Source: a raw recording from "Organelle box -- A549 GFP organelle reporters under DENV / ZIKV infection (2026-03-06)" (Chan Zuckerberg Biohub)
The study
Live A549 human lung adenocarcinoma cells, each well carrying one GFP-tagged organelle marker (MAP4, TOMM70, VPS35, ATG101, ATP1B3 or PEX3), were imaged in 3D every 6 h on a spinning-disk confocal, in two uninfected wells, one with Dengue virus and one with Zika virus per marker.

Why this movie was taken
It is one of 9 Zika fields (well D5) with the ATP1B3 marker, part of a systematic collection comparing organelles across conditions; it was not chosen for what it shows. Left: GFP-tagged ATP1B3, a plasma membrane marker, as a maximum projection that may not span the cells' full depth (gamma 0.7, fixed contrast; the brightest parts can saturate). Right: label-free phase, one plane, reconstructed from brightfield. 0.353 µm per pixel. Four frames, at 0, 6, 12 and 18 h after the first; filming began a few hours after virus was added, at an unstated dose. No channel reports which cells are infected. Cells can move, divide or detach unseen between frames. Bleaching, drift and focus are uncorrected. Fields of one well may overlap and are not independent replicates.

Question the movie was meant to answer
Do the distribution and brightness of the ATP1B3 reporter, and the shape, number and arrangement of the cells, change over 18 h in a Zika-exposed well, and if so how does this compare with uninfected wells?

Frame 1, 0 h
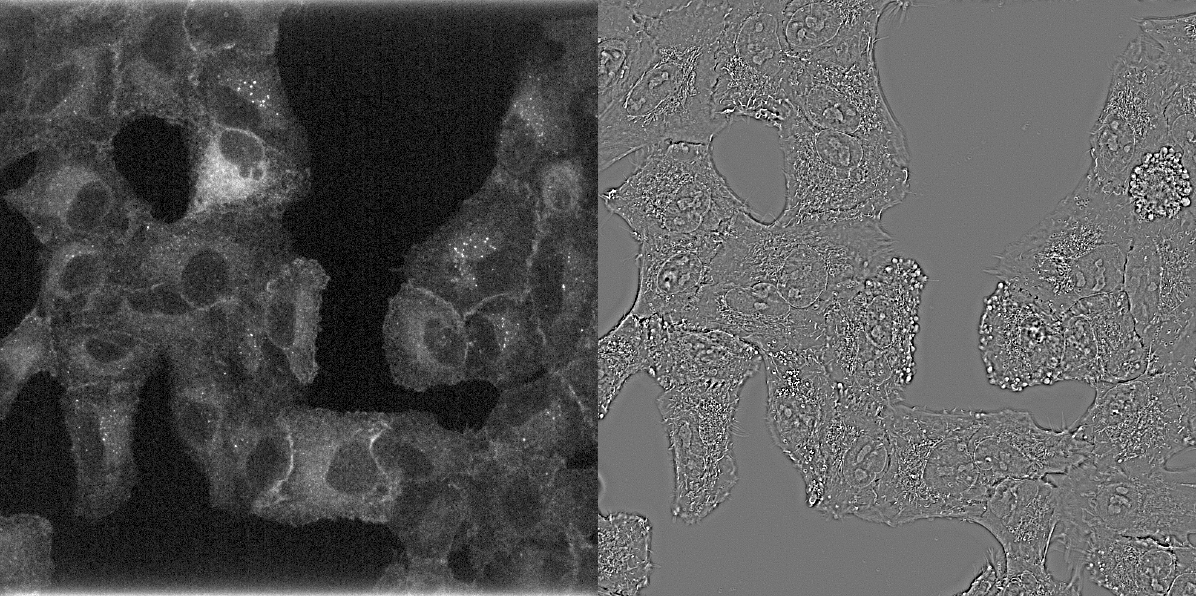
These A549 lung epithelial cells carry GFP on ATP1B3, the β3 subunit of the Na⁺,K⁺-ATPase. In cells generally, β subunits pair with the catalytic α subunit in the ER, and the assembled pump moves through the Golgi to the plasma membrane, where it exports sodium and imports potassium. Zika enters by endocytosis and replicates on remodelled ER, so infection could alter the reporter's synthesis, export or recycling, as well as cell adhesion and survival.

At this first time point, a few hours after virus addition, most cells are spread and attached in islands separated by open substrate. ATP1B3 lines some cell–cell contacts, where two membranes meet edge-on, and gives a weak haze over the flat cell bodies, while nuclei exclude it. Clustered puncta in several cells are probably endosomes or lysosomes; uninfected wells show them just as often at this time. One cell beside the gap holds far more reporter, around its nucleus and along the nuclear rim, suggesting ER retention; high expression could explain this as well as infection. Dark round profiles indenting that signal could be vacuoles or nuclear lobes.

Phase shows one rounded, heavily blebbed cell, which may be dying or only weakly attached, since ATP1B3 beneath it still outlines a round, nucleus-like profile. Two other cells have knobbly free edges. Uninfected cultures contain blebbed cells too, so none of this identifies infection; it sets the baseline.

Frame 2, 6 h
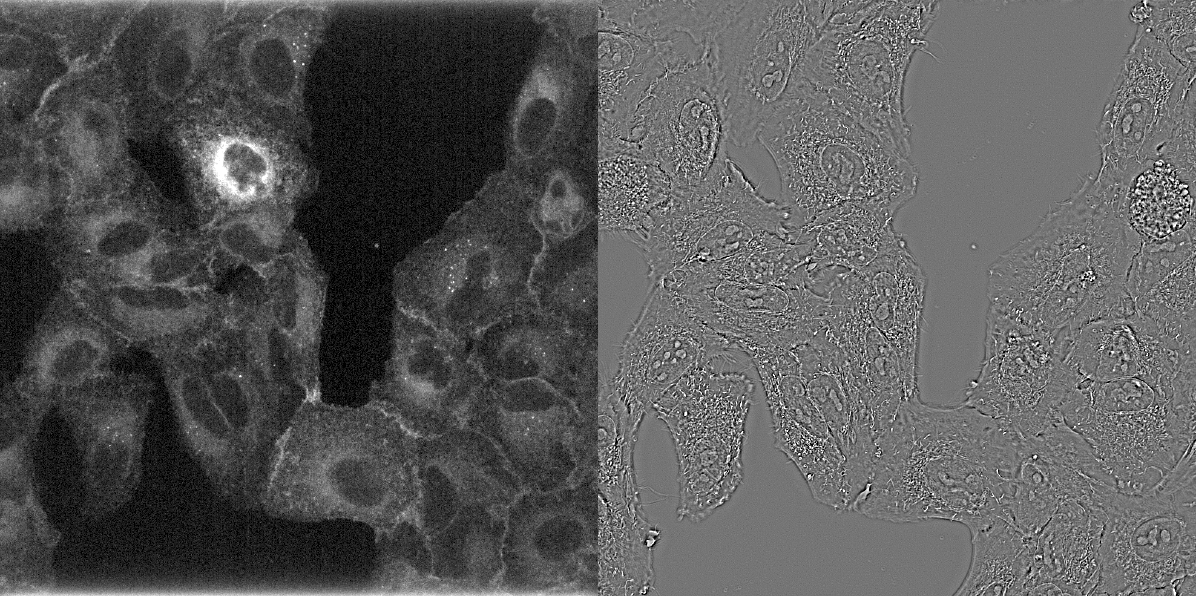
The high-expressing cell has gathered its ATP1B3 into a brighter collar around the nucleus, where at 0 h most of it lay to one side. Its outer cytoplasm keeps a granular haze, and phase shows it still flat and attached, so this is a redistribution inside a spread cell, without rounding up. The reporter probably sits in ER drawn around the nucleus. In a human cell line, Zika compacts the ER around the nucleus by about 12 h of infection, before gathering it beside a bean-shaped nucleus (PMC8699624), which would fit, but overexpression with slow export, or ER stress, could look the same, and no neighbour matches it.

Elsewhere the epithelium stays adherent and motile. Cells have covered about two thirds of the small gap, and the cells with knobbly edges now have smoother borders, so that blebbing was probably reversible. The granular cell is still rounded, and the ATP1B3 at its site now surrounds several dark, vacuole-like profiles. ATP1B3 still lines contacts, suggesting surface pump persists. The clustered puncta are fewer or fainter, but they decline similarly in uninfected wells, so culture age, endosomal turnover or focus explains this better than Zika. Nothing here shows widespread cytopathic effect.

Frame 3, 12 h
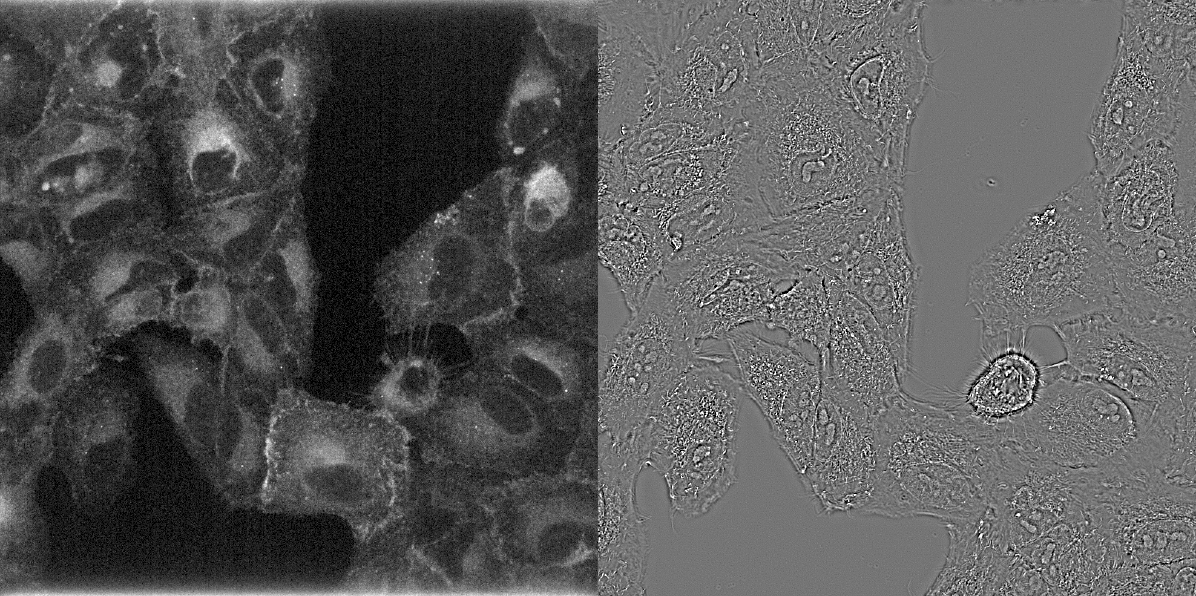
Several cells now hold ATP1B3 in a compact pool against one side of the nucleus, which is often curved around it. The clearest is across the gap, where the rounded granular cell is no longer seen and a flat cell lies instead; others are scattered through both islands. Uninfected wells of the same age also contain juxtanuclear pools and some notched nuclei, from Golgi traffic or thicker cytoplasm, but fewer pools stand out so strongly: about 18 bright sites here against 2–7 per uninfected field, and 11 and 18 in two other fields of this well. In Zika-infected A549 cells, replication vesicles cluster asymmetrically beside the nucleus (PMC13288479), so ER gathered by infection is a reasonable explanation, though no channel shows virus.

The high-expressing cell's collar has dimmed and opened into a one-sided cap with thin arms along the nuclear rim. Typical signal across the field fell far less, so bleaching alone is unlikely; export, degradation or reduced synthesis could each explain it. The 6 h collar was therefore a transient state.

One cell has rounded up beside a newly opened gap, tethered by ATP1B3-lined retraction fibres. Mitosis and early detachment both remain possible; uninfected wells show similar rounded, tethered cells, so this need not be viral injury. Neighbouring cells keep ATP1B3 along irregular margins, so surface pump persists.

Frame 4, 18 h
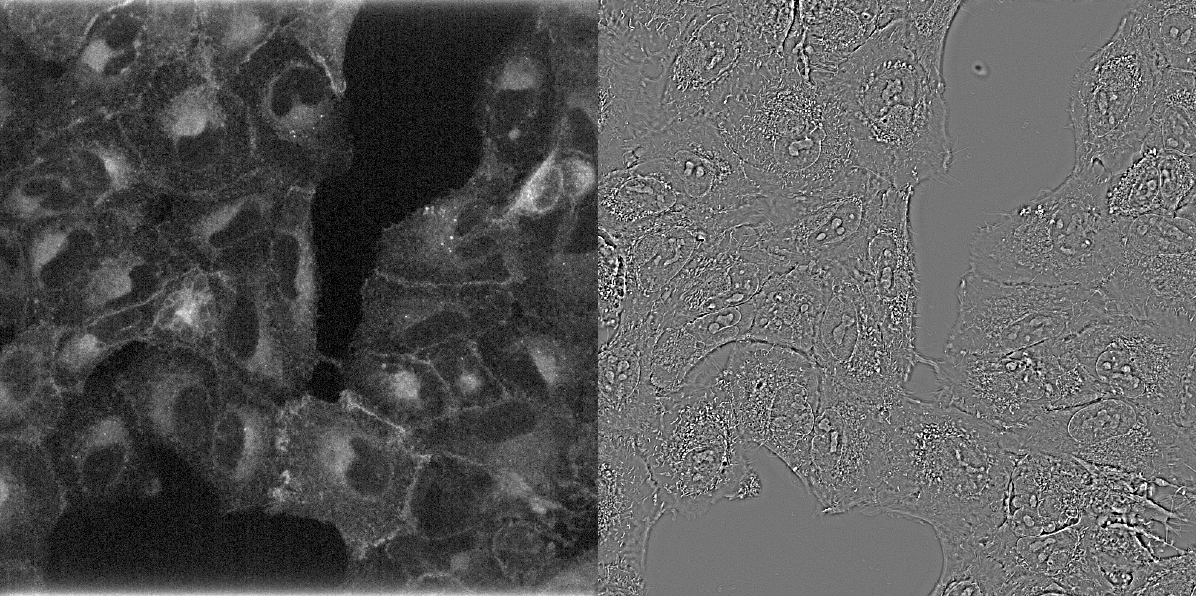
The rounded cell has probably completed mitosis. Beside where it stood, two small, flat cells now lie next to each other, separated by an ATP1B3-lined contact, each with its own perinuclear pool. Detachment and replacement by migrating neighbours is now less likely, though division itself fell between frames. Across the gap, the single cell with the strongest pool at 12 h has given way to two closely apposed nuclei, each with bright ATP1B3 and a labelled line between them; this may be a second division, or a cell moving in. Neighbours have closed the gap beside the rounded cell, spread further into the lower cleft and formed a thin bridge across the base of the main gap, so adhesion and motility persist.

More cells hold ATP1B3 in a one-sided pool, several nested in a curved or notched nucleus, while contacts stay labelled. About 27 bright sites stand out here, against 4–8 per uninfected field at the same time. Ordinary Golgi or recycling endosomes occur in both conditions, so this excess makes Zika-driven ER crowding more likely without proving it. The high-expressing cell, recognisable by the same bent nucleolus as at 12 h, has almost lost its rim arms, leaving a dimmer, compact cap.

A small cell above the lower gap shows bright, radiating folds, probably membrane gathered by contraction or overlap; an uninfected well shows a similar cell, so this is not specific to virus. Phase shows streaked, wrinkled cells in the lower right island, perhaps early retraction. By 18 h there is local stress at most, without widespread cell loss.

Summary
ATP1B3 is the β subunit of the sodium–potassium pump. It normally assembles with the α subunit in the ER and travels through the Golgi to the cell surface. At 0 h the reporter marked some cell contacts, a weak cytoplasmic haze and scattered puncta, probably endosomes or lysosomes. One cell carried far more reporter around its nucleus; by 6 h this formed a bright collar, which became a cap by 12 h and the dimmer, compact pool seen at 18 h. Between 12 and 18 h, similar but weaker one-sided pools became common, some nested against curved or notched nuclei, while contacts stayed labelled. Pump signal therefore became concentrated inside cells, while typical signal over the rest of the layer fell slightly. The epithelium kept migrating, closing the small gap by 12 h and narrowing the clefts by 18 h. A cell rounded at 12 h probably divided, leaving two adjoining flat cells. A blebbed cell seen at 0 and 6 h was gone by 12 h, replaced by a flat cell that may itself have divided by 18 h. Late wrinkling stayed local.

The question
Largely answered for distribution, with limits. Here bright internal pools rose from about 5 to 27, and the brightest 1% of cell area went from 3.1 to about 3.6 times the median. Two other fields of this well reached 16 and 18 pools; three fields from two uninfected wells began alike (6–11) and ended with 4–8. Median brightness fell 11–13% in the three Zika fields and rose 12–30% in the uninfected ones, so part of the contrast reflects a dimmer surround: counted at fixed brightness, the conditions differ less and overlap. Contact labelling persisted. Spreading did not distinguish the conditions: open substrate fell from 27% to 14% here and from 22–37% to 3–15% in uninfected fields. There was no widespread loss; edge crossing prevents a cell count. The pools are therefore associated with Zika exposure, but this rests on one Zika well with possibly overlapping fields, well-to-well differences remain possible, and no infected cell is identified.

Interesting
1. Some pools face a nuclear concavity. In other work, Zika gathers ER beside a bean-shaped nucleus between 12 and 24 h of infection (PMC8699624), and in A549 cells replication vesicles cluster on one side (PMC13288479), which matches the place and timing. Uninfected cells here also show some pools and notched nuclei, so the notch alone is not diagnostic; its frequency could not be measured reliably. Staining for Zika NS3 or double-stranded RNA with ER and Golgi markers, in both conditions, would separate these.

2. Bright puncta were prominent at 0 h and sparser later, as pools appeared, but they declined equally in uninfected wells. Transfer of endosomal pump into Zika-driven pools is therefore unsupported; culture age or recovery from handling is more likely. Imaging mock and Zika wells every few minutes with RAB11 and LAMP1 would test this.

3. The blebbed cell at 0 and 6 h gave way by 12 h to a flat cell with a strong ATP1B3 pool, and by 18 h to two bright, adjoining nuclei. It may have respread and divided, or detached from above a flat cell, so blebbing need not have meant death. Confidence in the sequence at this site is moderate, and in its mechanism low. Frequent imaging with a caspase reporter and a nuclear label would decide.

